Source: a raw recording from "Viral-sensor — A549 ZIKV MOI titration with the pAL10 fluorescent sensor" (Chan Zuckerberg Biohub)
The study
Live A549 human lung adenocarcinoma cells carrying the fluorescent Zika-virus sensor pAL10 were filmed on a Dragonfly confocal, as one uninfected well and three wells given Zika virus at MOI 0.2, 1 or 5, with 16 fields per well. The collection is part of a viral-sensor timelapse effort.

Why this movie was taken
It is one field of the uninfected control, for comparison with the infected wells. Left: sensor fluorescence (GFP channel, white). Right: label-free phase of the same field, one plane. From general knowledge, not the record, such sensors are anchored in the endoplasmic reticulum and are designed to move into the nucleus when the viral protease cuts them. 100 frames, 30 min apart, 0 to 49.5 h after the first frame; 0.412 µm per pixel. Fluorescence is a projection that may not span the cells' whole depth, shown with gamma 0.7 and fixed contrast; the brightest parts can saturate. Bleaching, drift and focus are uncorrected. Fields of a well can overlap. The recording was not chosen for its content and may be uneventful.

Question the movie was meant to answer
Without added virus, where is the sensor signal in the cells, and do its distribution or brightness, or the cells themselves, change over about two days?

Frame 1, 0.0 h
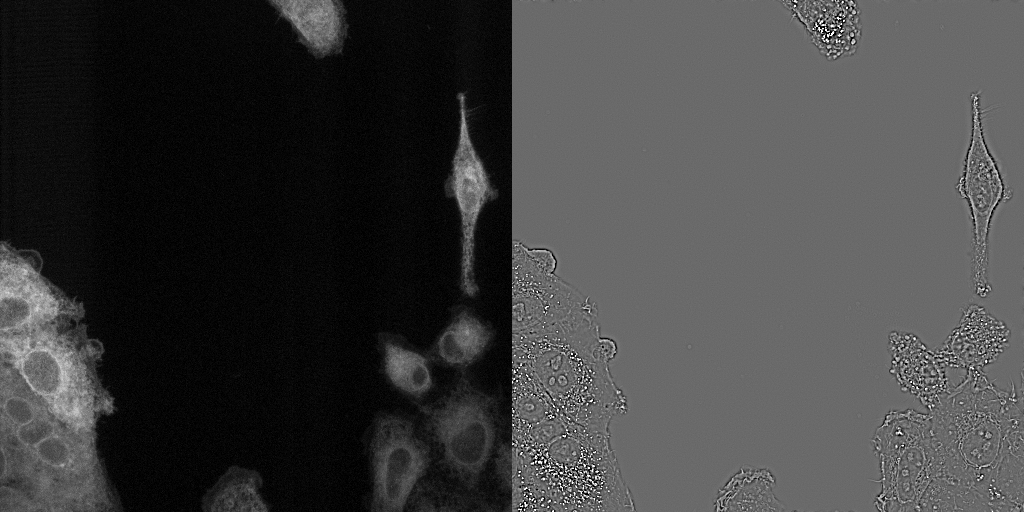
These A549 lung epithelial cells carry pAL10 mainly in the endoplasmic reticulum, the state expected of an uncut sensor. Its signal forms a mesh through the cytoplasm and a thin bright rim around each nucleus, where the outer nuclear membrane is continuous with the ER, while the nuclear interiors stay darker. They are not black, which could be ER above or below the nucleus in the projection or a little free sensor. By design, the Zika protease, which works at ER membranes, would probably cut the tether and let the fluorescent part enter the nucleus. With no virus added, this well tests whether that shift, or a change in brightness, happens anyway through cell stress, division or leaky cleavage.

The cells are sparse, with islands bordering a large open area they could migrate or divide into. Sensor level differs between neighbours, probably because expression varies from cell to cell. In the large island, cells facing the gap push out ruffles and rounded, bleb-like protrusions, so their edges look active. Several nuclei lie close together in the dimmer region behind, perhaps in one multinucleate cell. A lone spindle-shaped cell stretches between two long processes, as migrating cells often do. Phase shows nucleoli and many cytoplasmic granules, possibly lipid droplets or lamellar bodies.

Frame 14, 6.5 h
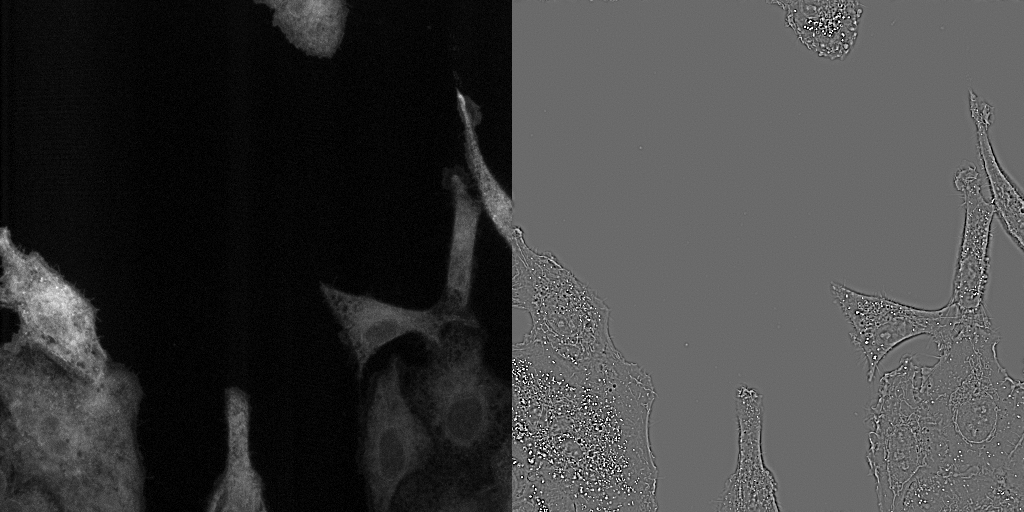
The A549 cells crawl and reshape themselves while the sensor stays mainly in the cytoplasm. The two small, compact cells on the right spread within the first hour, then touch, part and touch again. They might be recent daughters, but no division is visible. Their signal dims, partly as the same ER thins over a larger area. The dim island cell fades too, and the typical signal over cell-covered area falls by about a quarter in the first 4.5 h, so bleaching or lower expression probably contributes. By 6.5 h one of the pair has become a column with a ruffled tip, while the spindle cell has shifted partly out of the field. The cell below the gap extends, retracts and re-extends a process, so protrusion is not persistent.

In the large island, the bright cell draws into a compact strip and a hole opens behind it, as its dim neighbour pushes a broad lamella into the open area. The neighbour's nuclei stay clustered without a visible border, favouring one multinucleate cell. Nuclear outlines blur in both cells after 4.5 h, but without nuclear enrichment, and the flat cells on the right keep darker nuclei. Overlying ER or a local focus change is therefore likelier than sensor cleavage.

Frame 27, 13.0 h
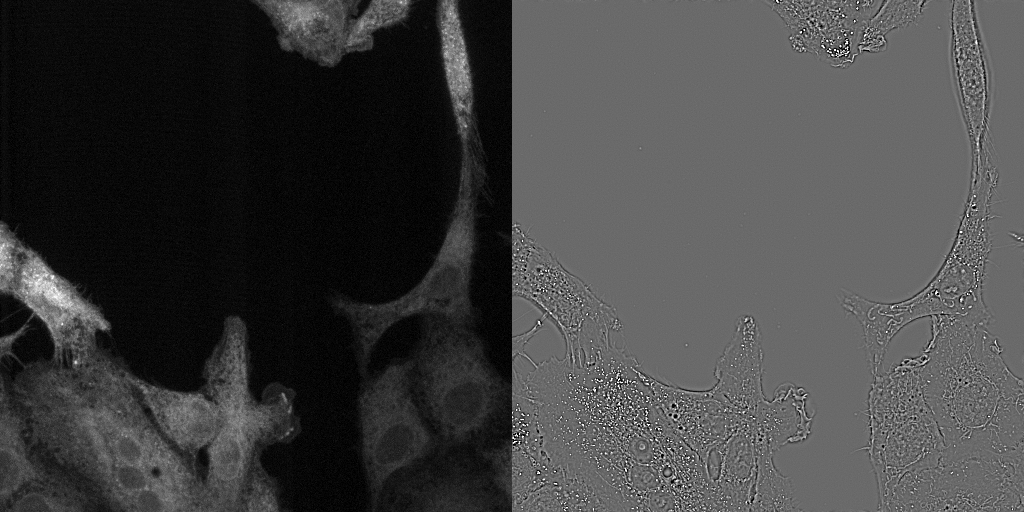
The bright island cell divides between 8.5 and 10 h. It is broad and flat at 8.5 h, draws in at 9.0 h and is a sphere amid a fan of retraction fibres at 9.5 h; half an hour later two compact cells of similar sensor level lie in its place. Mitotic rounding is therefore caught, and only cleavage falls between frames. A thread joins the pair at 11 h, perhaps an intercellular bridge or just another fibre. The upper one has respread along the island edge by 13 h. Dark nuclei with bright rims are visible in the pair at 11 h, so sensor did not visibly stay in the nuclei after this division.

The dim neighbour narrows and now shows several dark nuclei within continuous cytoplasm, strengthening the multinucleate reading and arguing against cleavage as the cause of the earlier blur. The cell below the gap pulls in its process and settles against the island by 11 h. It keeps one dark nucleus and never rounds, while a second cell pushes up from below from 9.0 h, so arrival rather than division explains the two cells there.

On the right, the column-shaped cell leaves the field. The spindle cell migrates away from the arched cell, whose nucleus shifts into its lengthening arm. At the top, another cell enters beside a dim cell from 12.5 h.

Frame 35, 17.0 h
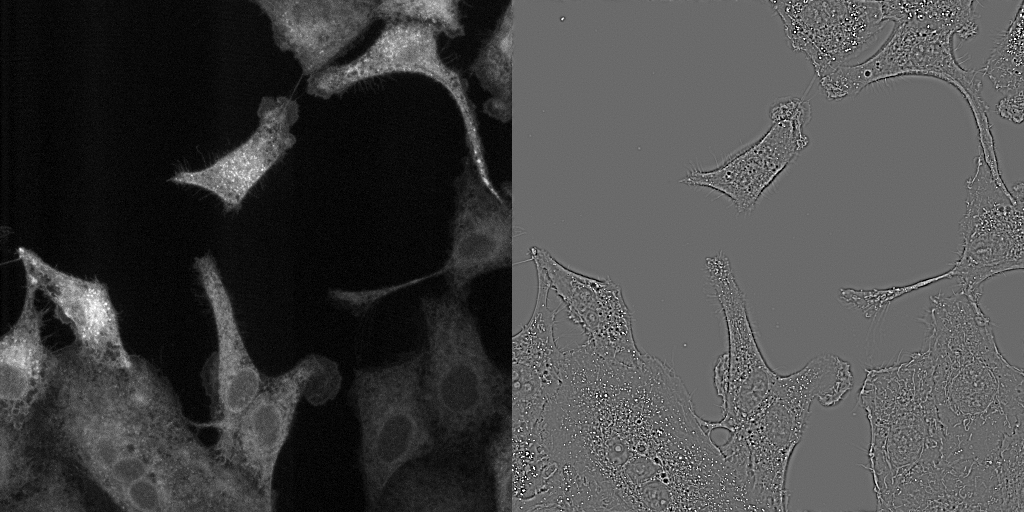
The sensor stays cytoplasmic through a burst of migration. The cell that entered beside the dim cell at the top slides along its edge, stretches into a strap, and by 16.5 h has pulled free behind a broad lamella, trailing retraction fibres. Half an hour later that lamella has collapsed and its ruffle faces back the way it came. This polarity reversal came when its front lay just short of the process growing up from the island; that process also loses its rounded tip. A brief touch and contact inhibition could explain both, though no contact is visible.

The spindle cell's body returns by 16.5 h and ruffles sideways, its tail still reaching the arched cell. The arched cell has drawn its nucleus and body back, leaving a thin arm. The probable sister cells touch again by 15.5 h. The upper one has bright, granular sensor beside its nucleus, probably ER piled up where the cell is thick. Nuclei in the cells below the gap remain rim-bounded, without enrichment, so vigorous shape change alone does not visibly relocate sensor.

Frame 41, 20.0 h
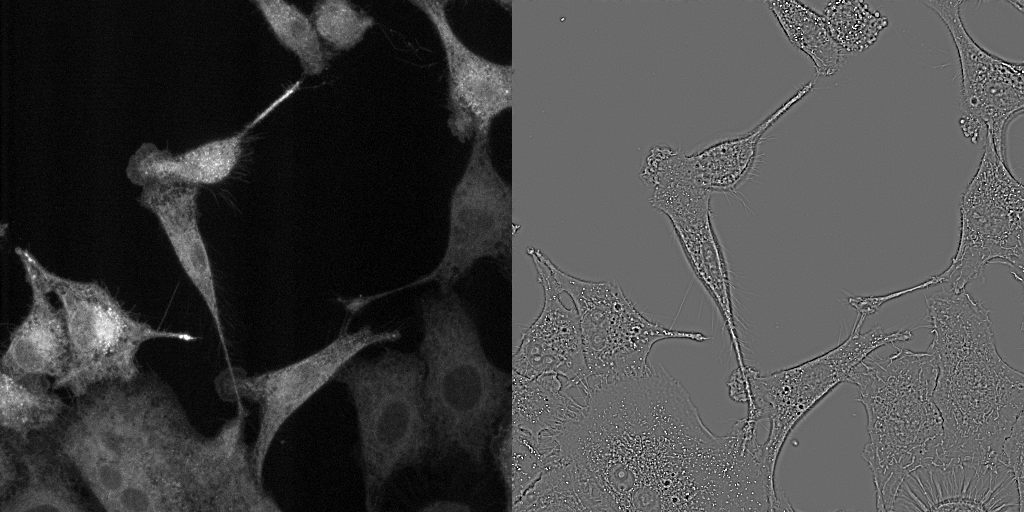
Contact inhibition of locomotion probably steers these cells. The process-bearing cell at the island swings sideways and touches the upper probable sister by 18 h. Half an hour later it has a new lamella facing the gap, then pulls away, drawing the sister into a bright-tipped process before the contact parts by 19.5 h. The strap cell likewise meets the spindle cell at 17.5 h, then the dim cell, and repolarizes away. By 20 h the two migrants' fronts meet. These visible contacts make the earlier contact-inhibition idea more plausible.

At the top, the dim cell probably divides. It is flat at 18 h and rounded amid retraction fibres at 18.5 h, and two compact cells sit there at 19 h, though cleavage itself falls between frames.

Elsewhere, resolvable nuclei stay rim-bounded without enrichment; the compact daughters are too thick to judge. The upper sister keeps its juxtanuclear granules while spreading, so thickness alone explains them less well; some sensor may sit in Golgi or lysosomal vesicles.

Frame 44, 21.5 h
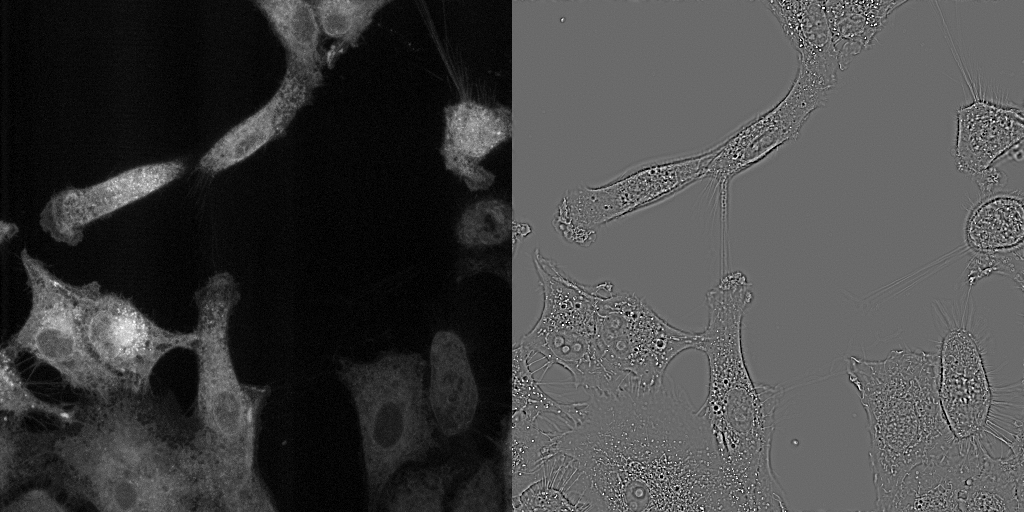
The two migrants pass and turn apart, as contact inhibition predicts. By 20.5 h the brighter strap cell has withdrawn its tail from the dim cell's daughters and the other cell has built an opposite lamella. They pull in opposite directions, and by 21.5 h sensor-filled ER has left the zone between them, although phase shows a cell strand still joining them; the second cell then reaches the daughters. The cell below the gap gives up its sideways process and grows a new front up the second migrant's tail, by then a thin, sensor-poor tether, perhaps guided by it. It meets the upper sister's process, whose bright tip fades.

On the right, between 21.0 and 21.5 h, the arched cell withdraws its arm and rounds up around a sensor-free bar, probably aligned chromosomes in the membrane-free zone that the spindle keeps clear of ER in other cells (PMC9066052). It is therefore most likely in mitosis. A flat neighbour shrinks to an oval amid retraction fibres and may be entering mitosis too. The brighter cell above contracts without rounding yet.

As the dim cell's daughters spread, their dark, rim-bounded nuclei show no visible sensor retention after the probable division. The oval has lost its clear dark nucleus, which envelope breakdown or overlying ER could explain without cleavage.

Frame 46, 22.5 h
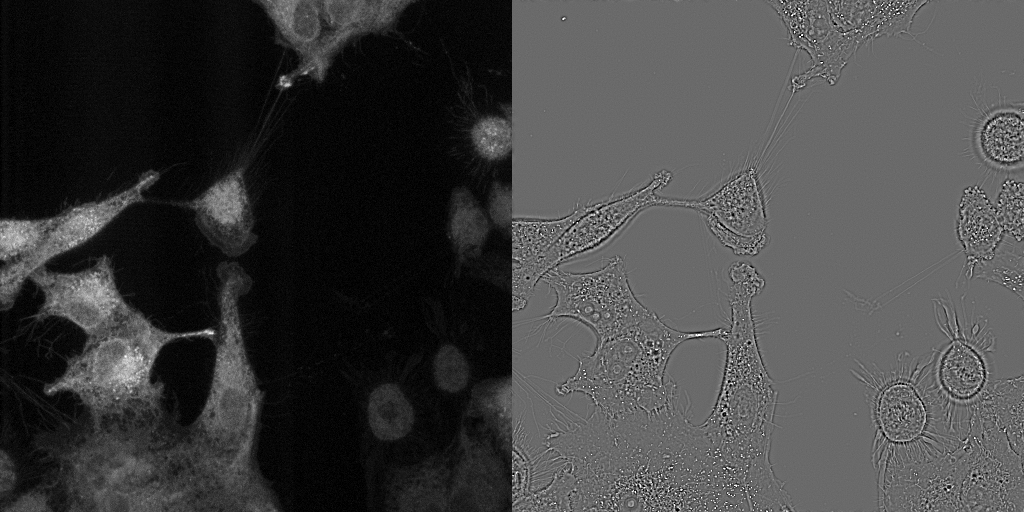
A cluster of cells on the right goes through mitosis. The arched cell, spherical around a sensor-free bar at 21.5 h, is already two touching bodies at 22.0 h, both blebbing by 22.5 h, so it almost certainly divided within half an hour, although the furrow itself falls between frames. The oval has become a sphere by 22.0 h. The flat cell beside it keeps a dark nucleus then, but is round amid retraction fibres half an hour later, as is the brighter cell above. Such fast, separate rounding favours mitosis over shared retraction, though stress is not excluded. Clear dark nuclei are lost in these spheres, but their thickness prevents judging sensor cleavage.

The second migrant snaps its tail free of the dim cell's daughters, leaving retraction fibres, and advances a sensor-poor lamella toward the island. The process there thins at 22.0 h, then rebuilds its ruffle facing it. A thin strand still links the two migrants, so they have separated their cell bodies but not yet their last membrane connection.

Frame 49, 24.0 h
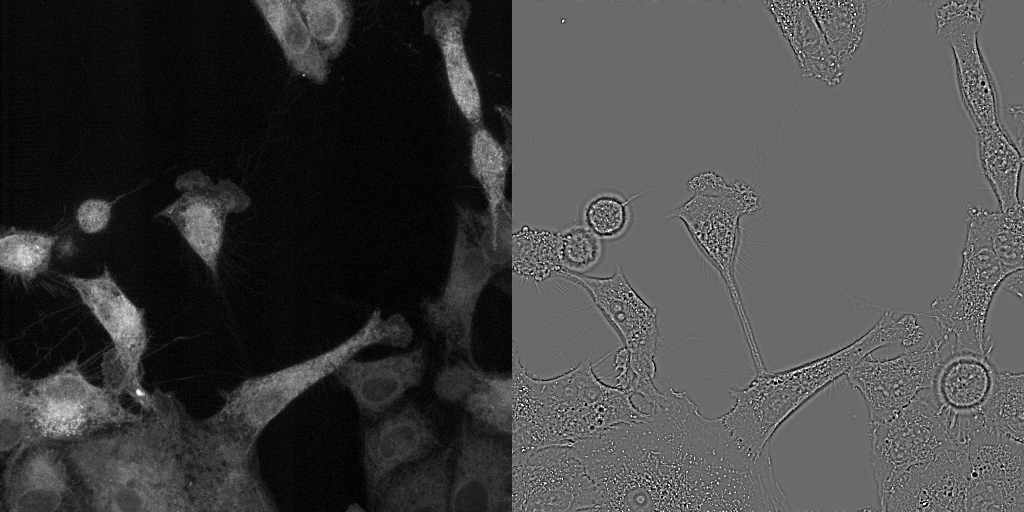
Several of the rounded cells were indeed in mitosis. The bright sphere at the upper right becomes two round cells by 23.0 h, which put out ruffles and stretch into a chain by 24.0 h. One of the paired spheres below is replaced by two spreading cells, and by 24.0 h flat cells there show dark, rim-bounded nuclei, so sensor again is not visibly retained after division. Its partner stays round, perhaps delayed in mitosis, though stress is possible. On the left, the strap cell withdraws its process and rounds by 23.5 h; two smaller spheres half an hour later suggest division. One has little sensor signal, probably because it lies outside the projected depth.

The second migrant meets the island process at 23.0 h, then reverses, building an opposite lamella while its tail stays attached. The island cell has already started a sideways front at 23.0 h, which reaches the cells on the right by 23.5 h. This paired repolarization again fits contact inhibition, and closes part of the gap.

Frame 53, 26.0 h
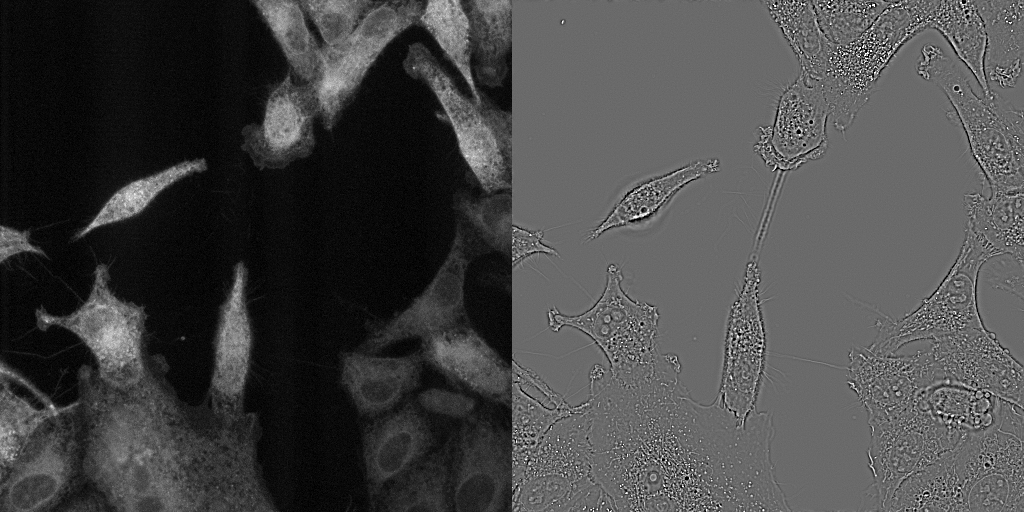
Migrating cells are remodelling the open area, and the sensor in flat cells still stays outside rim-bounded nuclei. The second migrant travels up toward the dim cell's daughters, contracts at 25.5 h, then touches the group and turns a ruffle back by 26.0 h, again consistent with contact inhibition. A newcomer, larger and full of phase granules, arrives beside the two daughters from 24.5 h and shares that contact. The migrant's centre is bright, probably thick perinuclear ER, but nuclear signal cannot be excluded in so compact a cell. Behind it, the island cell releases the right-hand cells and from 25.0 h builds a lamella along the migrant's tail, which may act as a guide or pull on it. By 26.0 h that lamella has narrowed to a tip on the remaining strand.

On the left, one rounded body respreads into a bipolar cell. The dimmer, out-of-focus sphere still sits at its end at 24.5 h, then is lost from view; a blurred halo over the bipolar cell at 26.0 h suggests that this second body now rides on top of it. The strap cell's division therefore remains probable. On the right, the long-rounded cell stays spherical until 25.5 h, at least 3.5 h, and elongates and blebs only at 26.0 h. That fits delayed mitotic exit, since its neighbours rounded and divided within about an hour; stress remains possible.

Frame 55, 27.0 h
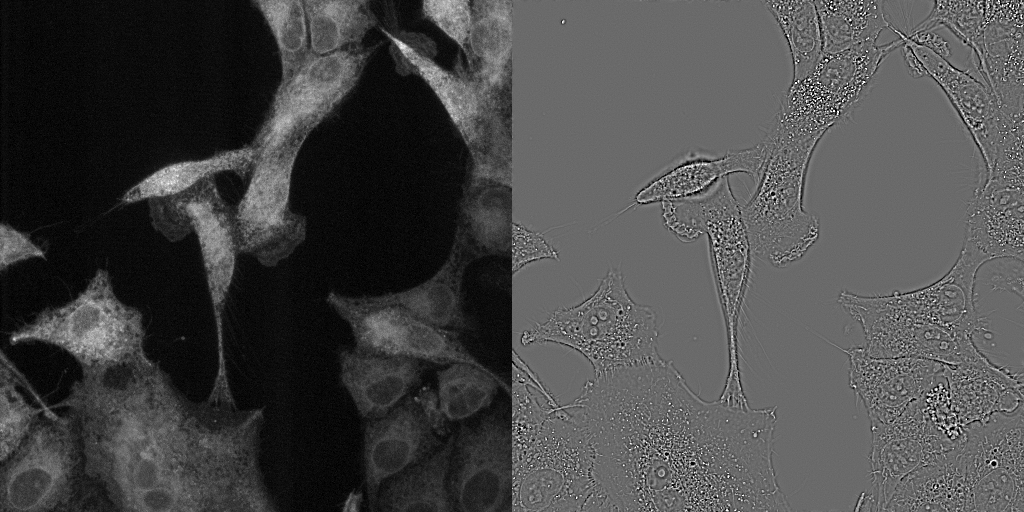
The island cell leaps into the gap, probably by following the strand and pulling itself off its old attachment. By 26.5 h it has raised a forked lamella just short of the second migrant's ruffle. By 27.0 h it has lost the fork's right arm, kept a left one beneath the bipolar cell, and thinned its rear to a tail splayed on the island. The bipolar cell meanwhile reaches the migrant and retracts its own tail. The migrant elongates alongside them with a front angled away, so contact appears to redirect these cells without always separating them. As the migrant flattens, its bright centre evens out, favouring thick ER over nuclear sensor; the island cell shows a darker nucleus at 26.5 h.

On the right, the long-rounded cell leaves mitosis badly. At 26.5 h it is a heap of blebs containing two sensor-bearing bodies. By 27.0 h one of these has spread into a cell with dark, rim-bounded nuclei packed side by side, while the other is a shrunken, granular, blebbing mass beside it. Strong blebbing is common as cells leave mitosis, so it need not mean death. Failed or unequal cytokinesis would give one cell with more than one nucleus and a small, perhaps dying, partner, and it happens here without added virus.

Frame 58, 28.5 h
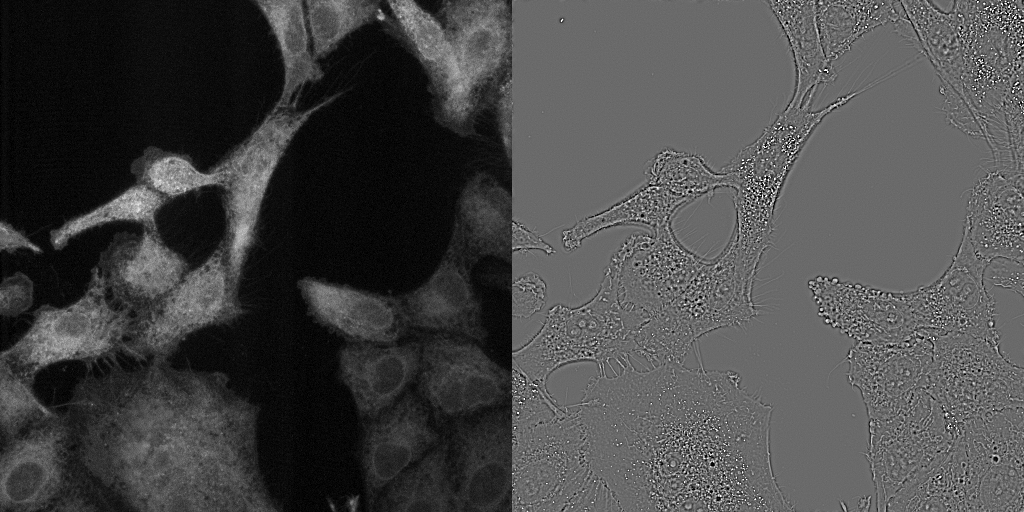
The loose chain of cells pulls itself back toward the island, closing one side of the gap. By 27.5 h the island cell broadens and turns a lamella toward its origin, still tethered by its tail; its sensor-filled tail is gone by 28.0 h, and its new front reaches the bright island cell by 28.5 h. The second migrant first pushes forward, then swings toward the same cell. The granular newcomer follows, stretching away from the dim cell's two daughters, which stay behind with their dark nuclei, until only a narrow neck and fibres visibly join them. Contact here seems to guide the cells rather than repel them, perhaps through adhesion and traction.

The bipolar cell resolves into two bodies at 28.0 h, without prior rounding, as expected if the strap cell's second daughter has settled beside the first.

On the right, the cell that left its long mitosis spreads out, with its nuclei pressed together inside one cytoplasm, and the granular mass beside it shrinks to debris by 28.5 h. Failed cytokinesis in this cell is therefore the likeliest outcome, and only a small fragment or a dying partner is lost. Its nuclei show no sensor enrichment, nor do other resolvable nuclei.

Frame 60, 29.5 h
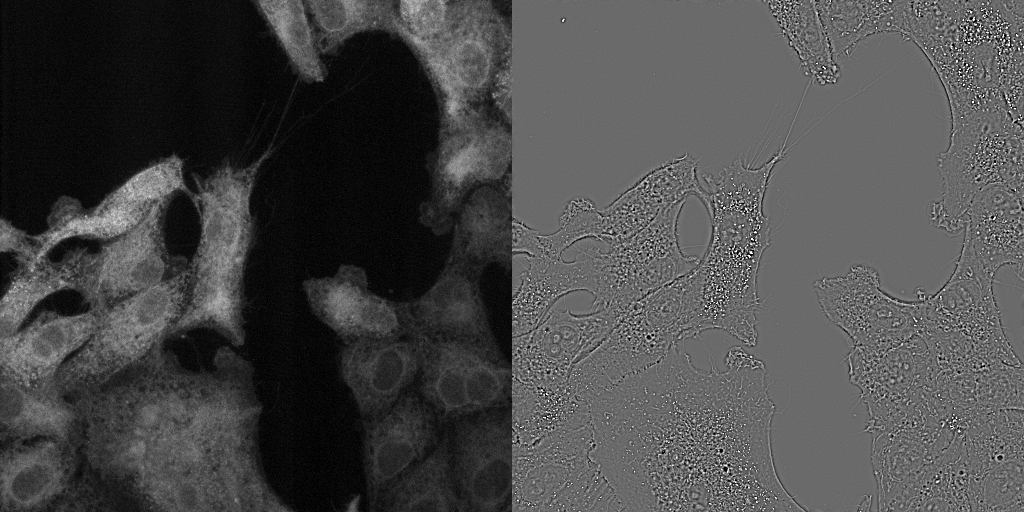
The chain of cells finishes contracting onto the island, and the granular newcomer leads it. Its rear thins to a neck by 29.0 h and then detaches from the cells above, leaving long retraction fibres, while its body shortens into a block with a concave front facing the large multinucleate cell. That sequence fits actomyosin contraction pulling against firm adhesions. The hole beside it narrows as the cells around it close in. The two bright bodies reach a neighbour at the left by 29.0 h, then overlap so closely that their border is lost.

On the right, cells advance down from the upper group and join those below by 29.5 h, making that margin continuous. The cell at the gap's right edge trades its blebby border for a broader ruffle. The cell that came through the long mitosis is now flat and clearly binucleate: two dark, equal-sized nuclei press together with no cell border between them, as failed cytokinesis would leave.

As the central cells flatten, rim-bounded nuclei reappear without sensor enrichment, again favouring thick ER over cleavage. The right edge cell's bright centre is ambiguous, probably ER over its nucleus.

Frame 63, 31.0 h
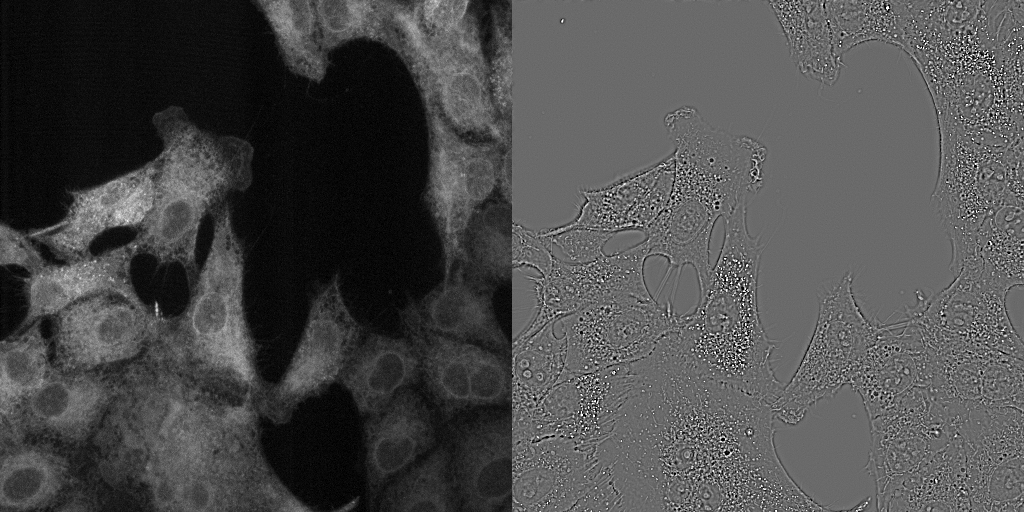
Cells bridge the gap through fast repolarization. The right edge cell, whose bright centre was ambiguous, contracts by 30.0 h and shows a darker nucleus, supporting ER over its nucleus rather than cleaved sensor. By 30.5 h it has swapped its outward ruffle for one facing the island, and by 31.0 h it meets the island margin. No contact triggers the reversal visibly, so contact inhibition isn't needed here.

Within the island, a cell beside the old hole pushes a sensor-poor lamella into the open area by 30.0 h, then forks it into two ruffles. Thin protrusions probably advance on actin before ER fills them. Its rear pulls away from neighbours, opening a new hole crossed by fibres.

The granular newcomer tapers behind as its nucleus moves toward the multinucleate cell, whose adjoining ruffle it meets; this looks like directed migration rather than contraction alone. Nuclei remain unenriched, including the pair in the binucleate cell. The two bright bodies lie pressed together as two lobes with an indistinct border, which fits two cells without proving it.

